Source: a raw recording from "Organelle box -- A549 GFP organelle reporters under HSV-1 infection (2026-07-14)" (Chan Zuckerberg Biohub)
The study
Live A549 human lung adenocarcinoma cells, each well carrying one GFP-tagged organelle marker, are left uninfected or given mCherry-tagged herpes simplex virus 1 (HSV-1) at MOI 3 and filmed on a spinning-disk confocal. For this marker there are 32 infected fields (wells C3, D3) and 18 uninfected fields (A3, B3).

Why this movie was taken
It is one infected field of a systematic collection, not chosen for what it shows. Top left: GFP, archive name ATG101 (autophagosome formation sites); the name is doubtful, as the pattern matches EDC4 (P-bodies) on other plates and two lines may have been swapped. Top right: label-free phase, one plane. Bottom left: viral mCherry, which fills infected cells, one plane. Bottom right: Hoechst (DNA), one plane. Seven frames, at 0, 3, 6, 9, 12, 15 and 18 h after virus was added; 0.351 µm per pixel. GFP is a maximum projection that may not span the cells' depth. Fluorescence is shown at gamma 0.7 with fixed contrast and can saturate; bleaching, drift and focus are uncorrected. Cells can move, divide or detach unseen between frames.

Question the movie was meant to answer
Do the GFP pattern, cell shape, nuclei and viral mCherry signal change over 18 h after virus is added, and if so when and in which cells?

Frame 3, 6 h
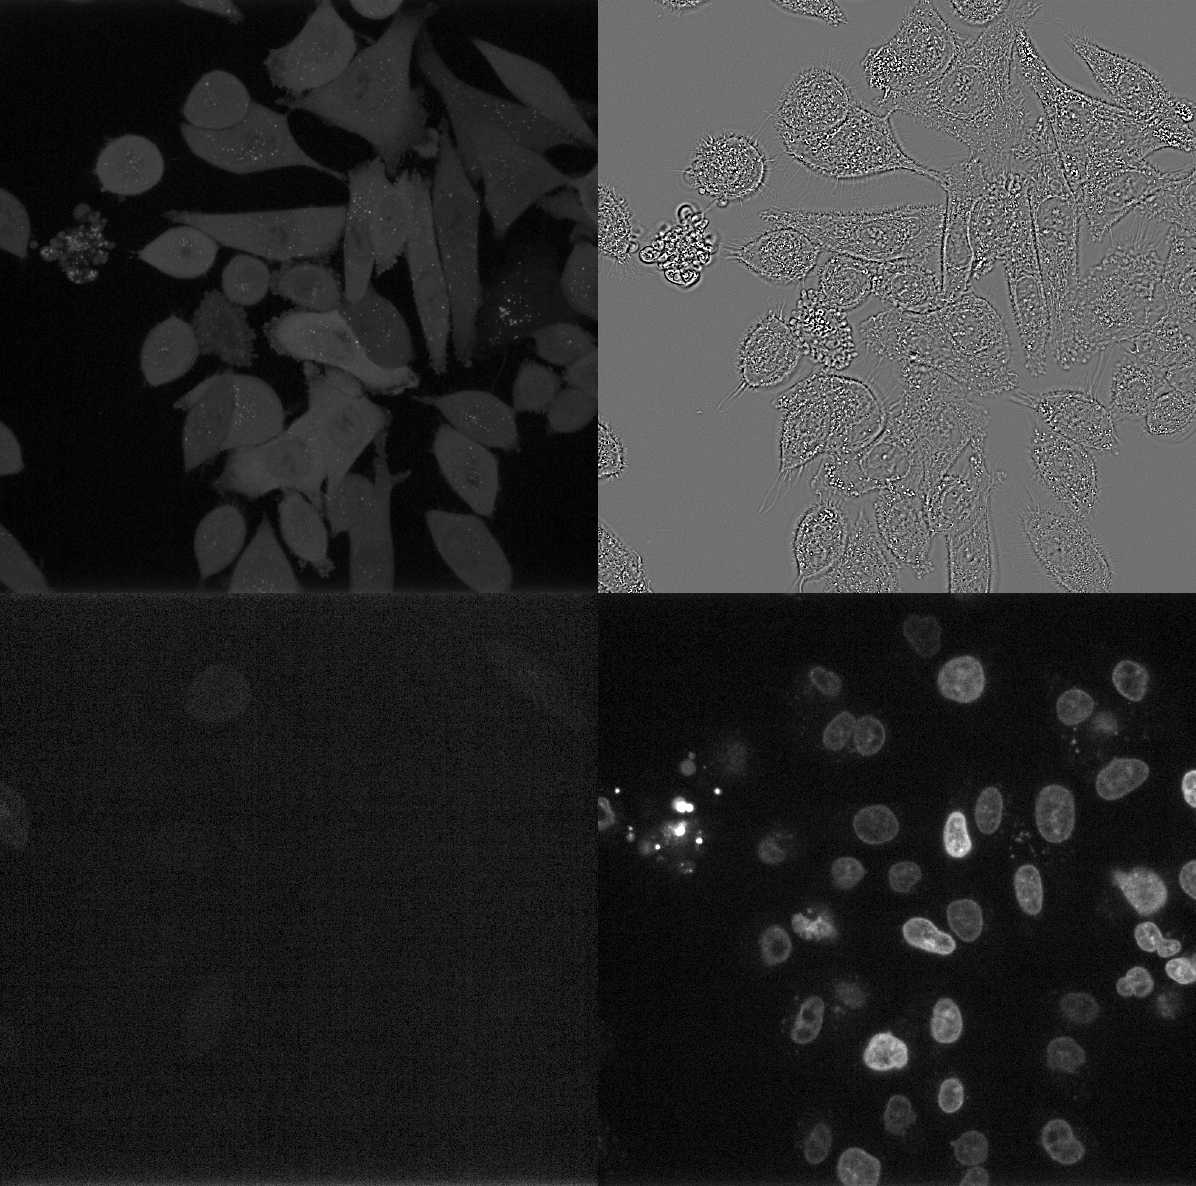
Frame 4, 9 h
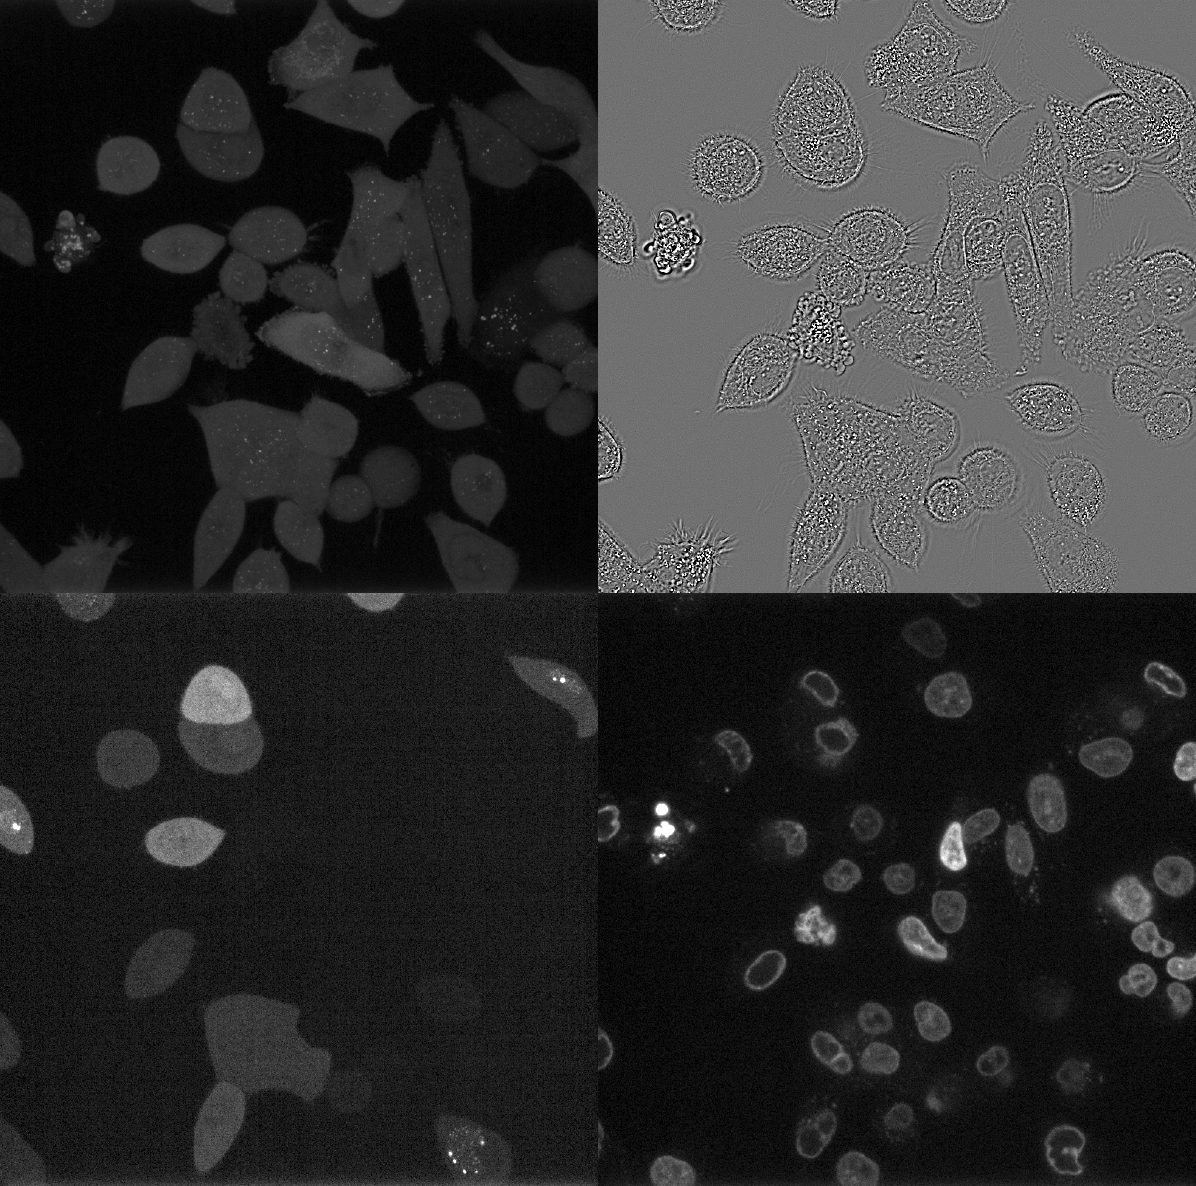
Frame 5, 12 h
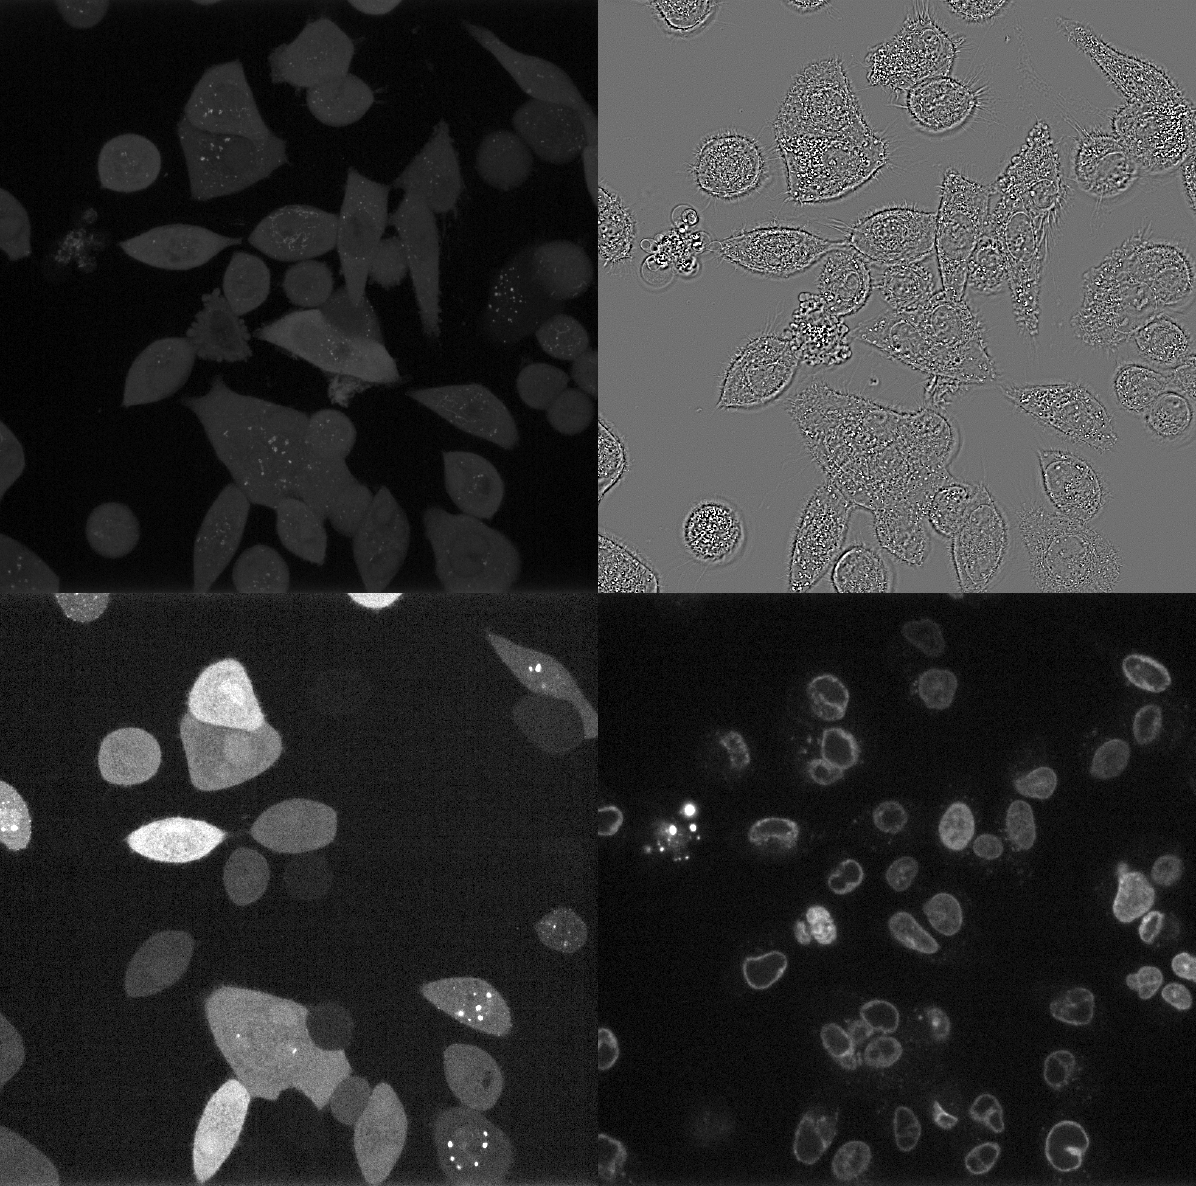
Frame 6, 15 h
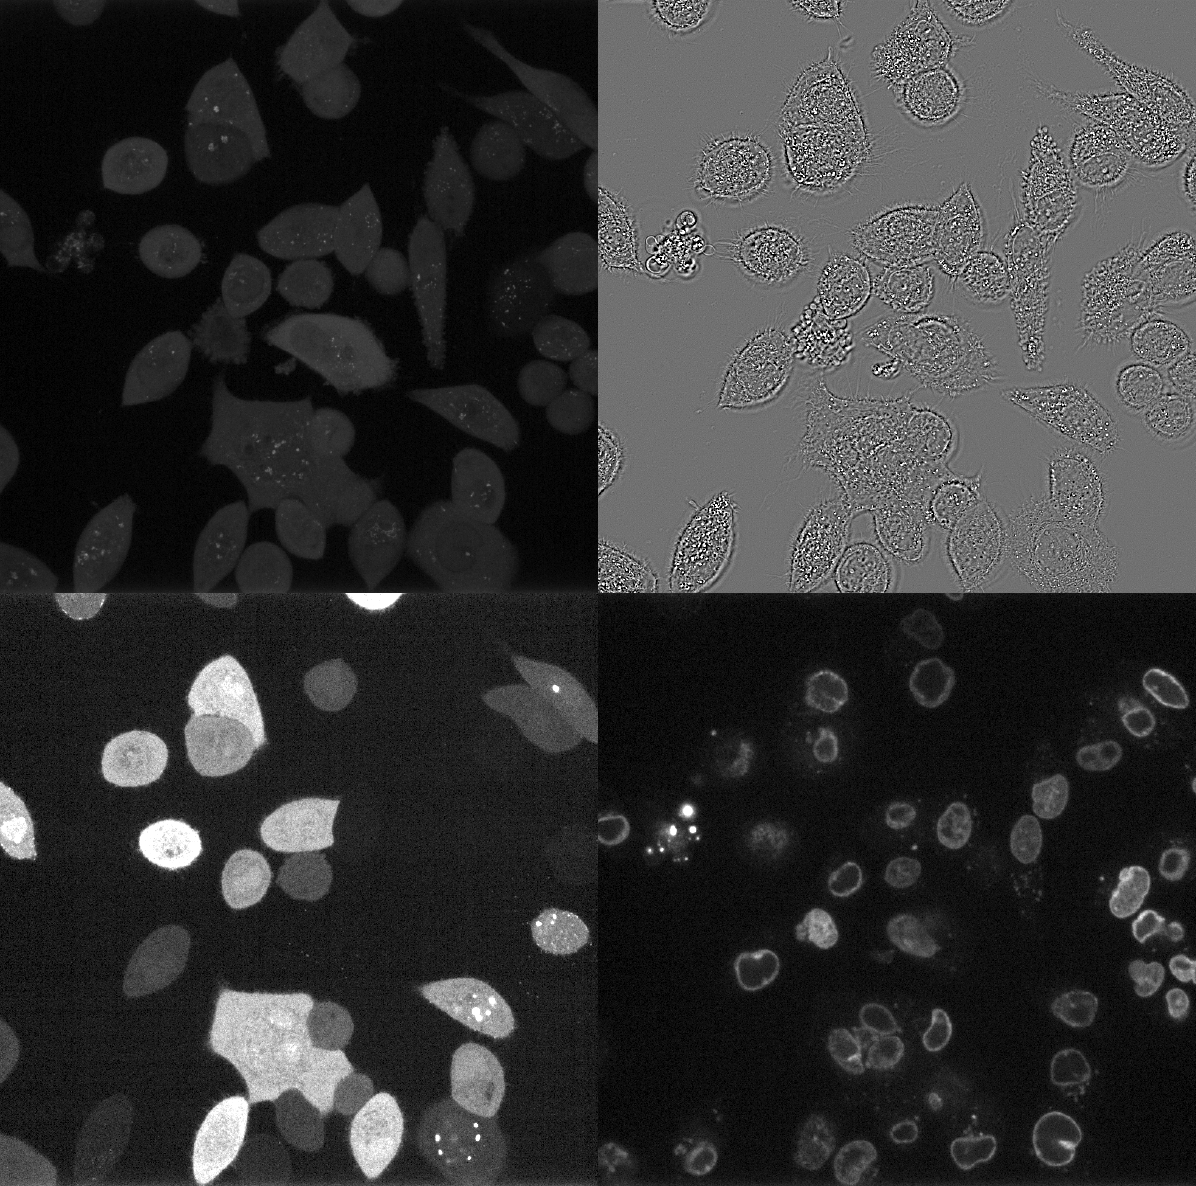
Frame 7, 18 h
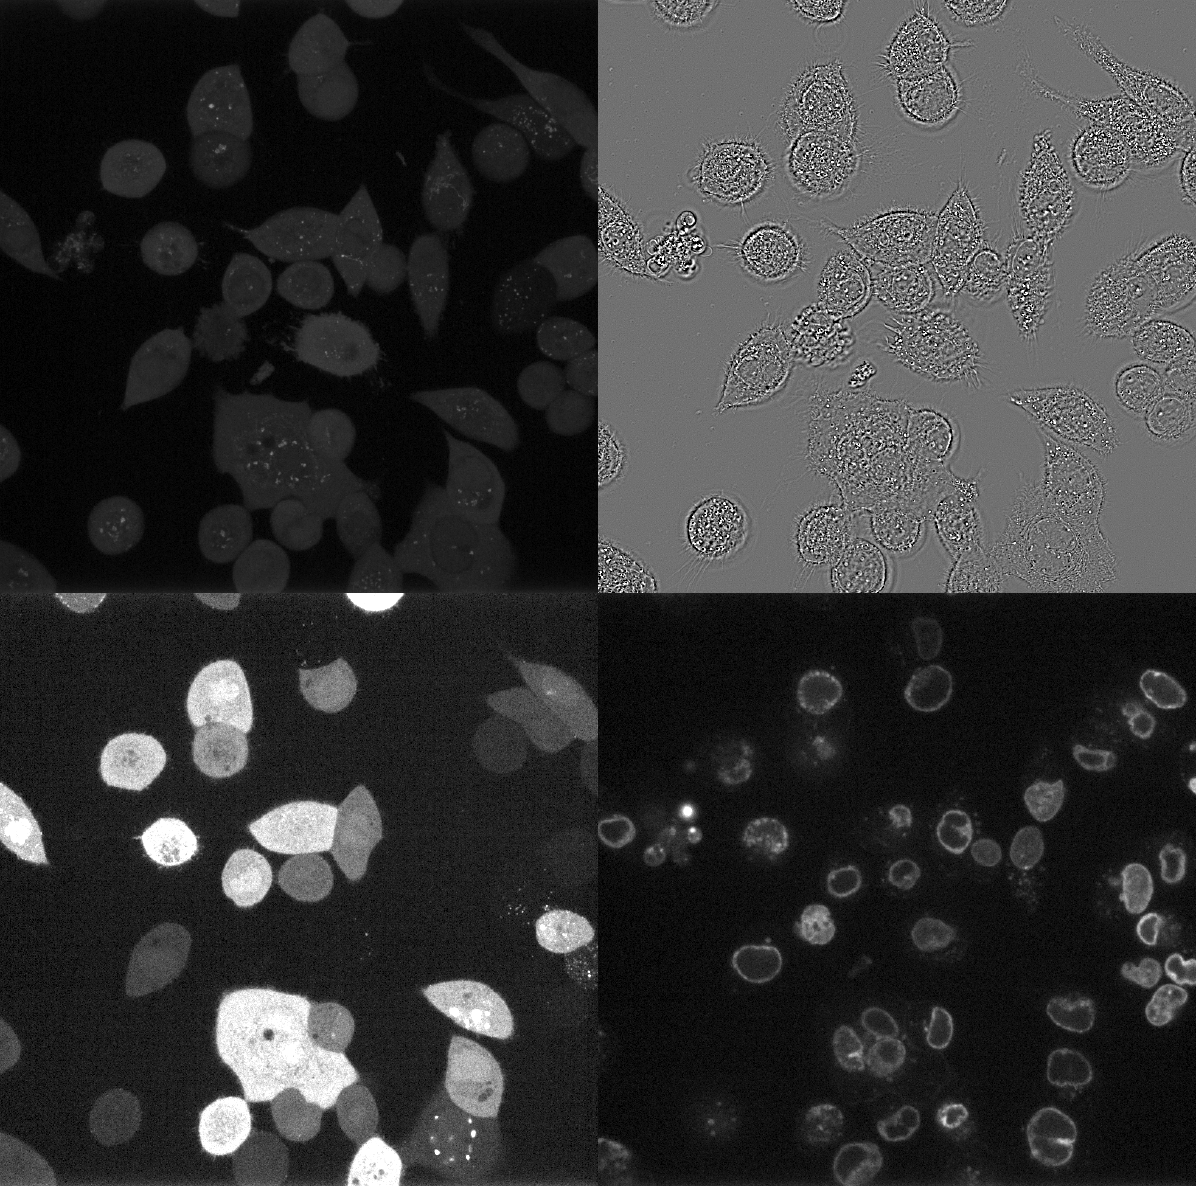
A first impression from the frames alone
Two forms of infection: cells that make large mCherry foci and cells that stay diffuse. Frames: the left-edge, upper-right, lower-right spindle and large lower-right cells have several bright foci, some as early as 9 h and in dim cells. The equally or more strongly expressing upper pair and left-centre spindle fill evenly or show at most broader nuclear brightening. So foci do not track expression level or time since onset in a simple way. Inference: a discrete split in outcome, reflecting the number of founding genomes, productive versus stalled assembly, or cell state. Focus in a single plane is an alternative.

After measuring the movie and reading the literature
Some infected cells concentrate viral mCherry in nuclear spots
In four films of cells given red-tagged herpes virus, 18 of 79 tracked infected cells gathered the red label into bright spots while the rest stayed even, a difference not accounted for by how red the cells were; why it happens is untested.

Most infected cells in these wells fill evenly with viral mCherry; 18 of 79 tracked cells in four infected fields also, or almost only, gather it into bright spots. The cause is untested: the virus construct is not named, and there is no capsid antibody, stock check, mCherry stack or progeny count.

The first reader's description holds. In the main movie the upper-right, left-edge and lower-right large cells carry spots at 9 h and the spindle by 12 h, while equally or more strongly labelled cells never show them. The pattern repeats in 3 of 3 other infected movies, and mCherry is at noise level in the one uninfected movie opened. Eleven of 17 automatic tracks show spots in two or more frames; six do so once.

Brightness does not account for it: diffuse level is the same in both classes, and at unsaturated levels the spot-to-cell ratio is two-component, though with intermediates and non-independent frames. Onsets overlap in 3 h bins. GFP is a projection, but mCherry and Hoechst are single planes, so projection cannot make the spots. A single plane can miss them: spotted nuclei are slightly sharper (p=0.04). Saturation hides spots in bright late cells. Both bias the count of spotted cells down.

In 8 hand-chosen clean cells, 74 of 74 spots lie inside the Hoechst outline. An all-cell count did not show this (149 of 360), being full of edge peaks, so the nuclear claim covers those 8 cells only.

One D_3_8 cell makes 10-14 peaks, some saturated, with off-spot signal only slightly above background. It suggested a separate soluble pool and particle pool of label, as in deliberate dual pseudorabies infections (PMC3116869). Two further tests did not support this: no second such cell was found in any movie, and spotted and diffuse cells have the same nuclear-to-cytoplasmic ratio away from spots (1.08 against 1.06, p=0.12). A mixed stock therefore remains possible (about 35%), but one fusion protein aggregating in some cells (about 45%) is at least as likely. Such aggregation of tagged VP26 is published (PMC3432071), although there the label is otherwise mainly nuclear, unlike the even filling here.

The first reader's causes, stalled assembly or genome number, gain no support. Chromatin is equally marginalised in spotted and diffuse cells (3.04 against 2.78, p=0.51); genome number was not measurable.

What remains is modest: in these four fields mCherry-positive cells are not one uniform class. Naming the construct, plaque-purifying the stock and staining capsid protein would decide why.

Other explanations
(a) and (b) as above.
(c) Productive versus stalled infection, or number of founding genomes (first reader). Genome number and progeny: untestable here. Chromatin marginalisation, a crude proxy for progress, does not differ (p=0.51; 22 of 56 diffuse cells reach the spotted median), which gives no support to diffuse cells being stalled. About 10%, overlapping with (a).
(d) Single focal plane. Against my reading: spotted nuclei are slightly sharper (0.196 against 0.186, p=0.04), so missed spots must inflate the diffuse class to some extent. For it: 26 of 64 diffuse segments are at least as sharp as the lower-quartile spotted cell. No mCherry stack exists. About 7% as sole cause.
(e) Expression level or age: no difference in level (p=0.95); age tested only by 3 h onset bins. About 5%. Saturation hides spots late in bright cells.
(f) GFP bleed-through or debris: under 3%; about 12% of peaks have some GFP, median none.

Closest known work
Nearest: PMC3432071 (passages and one section opened): tagged HSV-1 VP26 forms nuclear aggregates in a fraction of cells that grows with time (GFPVP26: 25% of nuclei at 6 h, 70% by 10 h) and depends on tag and cell type. Same: bright nuclear clumps in only some cells. Different: fixed Vero cells, known tag, signal otherwise mainly nuclear. Left as new here: only that, in live A549 cells, spots do not track diffuse level, plus one spots-only cell.
PMC3116869 (passages opened): pseudorabies VP26-mRFP labels nuclei and puncta, a second virus's dTomato fills cells; dual infection is marked by VP26-mRFP plus yellow/cyan. Similar patterns, made deliberately, in neurons.
PMC10901367 (passages opened): HSV-1 with soluble eYFP plus mCherry-VP26, so dual constructs exist, in two colours.
PMC9431706 (passages opened): HSV-1 colour mix at MOI 5, average 2.0 genomes expressed per cell; mCherry-UL25 virus; no spot split in the passages read.
PMC12153267 (passages opened): late-protein and progeny heterogeneity; no spot split found there.
PMC6570482 (passages opened): ICP4 localisation as a stage sequence, a different protein.
PMC5977239, PMC9241892 (passages opened): capsid-tagged viruses, no split in those passages. PMC5977213: opened, search words absent.

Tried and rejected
All-cell nuclear-location counts: contaminated by cell edges and clipped noise, and on their face below chance, so the nuclear claim is limited to 8 hand-chosen cells. Negative correlation of spot height with diffuse level (rho -0.73): ceiling effect of saturation. Two-pool prediction of different nuclear ratio in spotted cells: not found. Two-pool prediction of more spots-only cells: not found. Stalled-infection proxy: no difference. The 19 peaks in a saturated D_3_8 cell: clipping. Extracellular puncta were seen near spotted cells but not counted.

